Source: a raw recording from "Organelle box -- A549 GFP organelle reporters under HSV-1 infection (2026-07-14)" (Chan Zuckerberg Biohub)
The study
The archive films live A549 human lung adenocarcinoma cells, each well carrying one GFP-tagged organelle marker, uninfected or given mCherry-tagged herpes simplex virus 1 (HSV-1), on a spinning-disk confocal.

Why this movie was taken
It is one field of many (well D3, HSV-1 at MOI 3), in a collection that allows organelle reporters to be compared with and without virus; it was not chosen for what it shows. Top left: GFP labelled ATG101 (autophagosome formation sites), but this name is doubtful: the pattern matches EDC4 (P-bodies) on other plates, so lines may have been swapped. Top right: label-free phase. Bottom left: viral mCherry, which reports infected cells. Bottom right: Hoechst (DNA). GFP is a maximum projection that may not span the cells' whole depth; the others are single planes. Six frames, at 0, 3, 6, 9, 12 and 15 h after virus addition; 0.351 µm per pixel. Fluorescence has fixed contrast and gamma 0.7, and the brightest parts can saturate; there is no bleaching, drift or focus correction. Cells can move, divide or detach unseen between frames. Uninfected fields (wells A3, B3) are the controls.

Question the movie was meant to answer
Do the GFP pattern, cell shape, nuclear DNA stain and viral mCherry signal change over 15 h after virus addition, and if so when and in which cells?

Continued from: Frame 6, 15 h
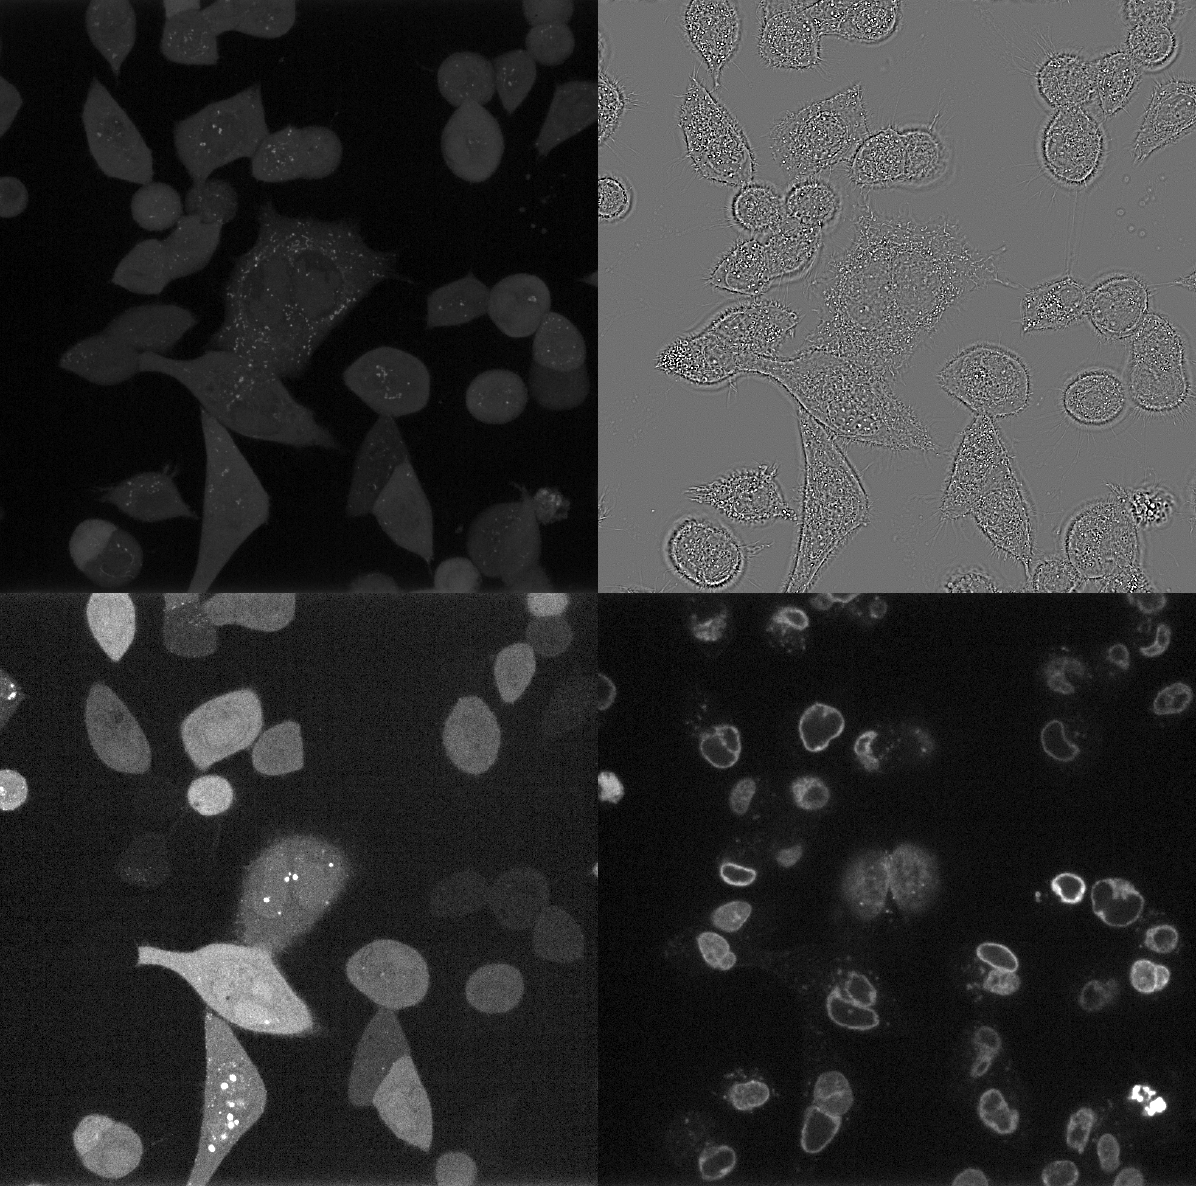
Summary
HSV-1 must deliver its genome to the nucleus before host cells make viral proteins, and these A549 cells show the resulting delay. At 0 h they were spread, with textured nuclei and GFP puncta above a diffuse pool. By 3 h many had fewer bright puncta, as did most uninfected fields, so this is probably recovery from handling. At 6 h mCherry appeared in a few cells, including a spindle-shaped cell whose chromatin had moved to the nuclear rim, probably displaced by viral replication compartments. Retraction was already widespread, and one mCherry-negative cell had collapsed into a blebbed ball, later with fragmented DNA.

By 9 h more cells expressed mCherry, had rimmed nuclei or had rounded up, and two neighbours came to share one outline. By 12 h expression reached about half the population. The late-responding central binucleate cell then acquired fine mCherry specks over its nuclei while its clustered GFP puncta dispersed. By 15 h a few large foci had replaced those specks, some rounded cells had elongated again, and puncta persisted or had reappeared in several infected cells.

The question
Largely yes, for all but the GFP puncta. Viral mCherry clearly rises: absent at 0 h, convincing in 3 of 37 nuclei at 6 h, 11 of 37 at 9 h, 19 of 36 at 12 h and 28 of 40 at 15 h. Chromatin rims appear from 6 h and are common by 9–15 h, and are almost absent from the uninfected fields, although the central cell never forms one. Overall Hoechst dimming is less informative, because uninfected cells also dim in some fields. Shape changes strongly: cell cover falls from 77% to 38% of the field, starting between 3 and 6 h and including mCherry-negative cells, while uninfected cells spread to cover about 90%. GFP puncta fall at 3 h with or without virus, then disperse, persist or reappear with no consistent link to mCherry. The diffuse GFP fades by about 40%, more than in the controls. The GFP protein's identity remains unsettled, and only one field per infected well in D3 and C3 and three uninfected fields were compared with this one.

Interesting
1. Chromatin remodelling can precede detectable mCherry. The oval binucleate cell and the cell above the spindle cell were hollowing at 6 h and mCherry-positive at 9 h; one nucleus of the right-hand oval cell was rimmed at 9 h, before its mCherry at 12 h. The reporter may mark a later viral stage, or be less sensitive. I am fairly confident of the order; ICP8 staining plus a viral DNA polymerase inhibitor would test the cause.

2. mCherry takes two forms: mostly diffuse in the oval and polygonal cells, but nuclear specks and then large foci in the central and triangular cells, over rimmed and unrimmed nuclei alike. Foci could be merging assembly sites or aggregates. The pattern is clear, its meaning uncertain; identify the tag, image every few minutes and use electron microscopy.

3. Some infected cells may fuse. Two cells separate at 3 h share one outline from 9 h and equal mCherry at 12 h, and another field of the same well gathers several nuclei into one cytoplasm. Overlap is not excluded; a membrane dye or mixed cells carrying two cytoplasmic labels would decide.

4. The central cell's GFP puncta multiply and disperse between 9 and 12 h, as its mCherry appears. Infection might alter microtubule transport or trigger new puncta. One cell makes this tentative; track puncta with labelled microtubules, endogenous EDC4 and ATG101 staining, and uninfected binucleate controls.

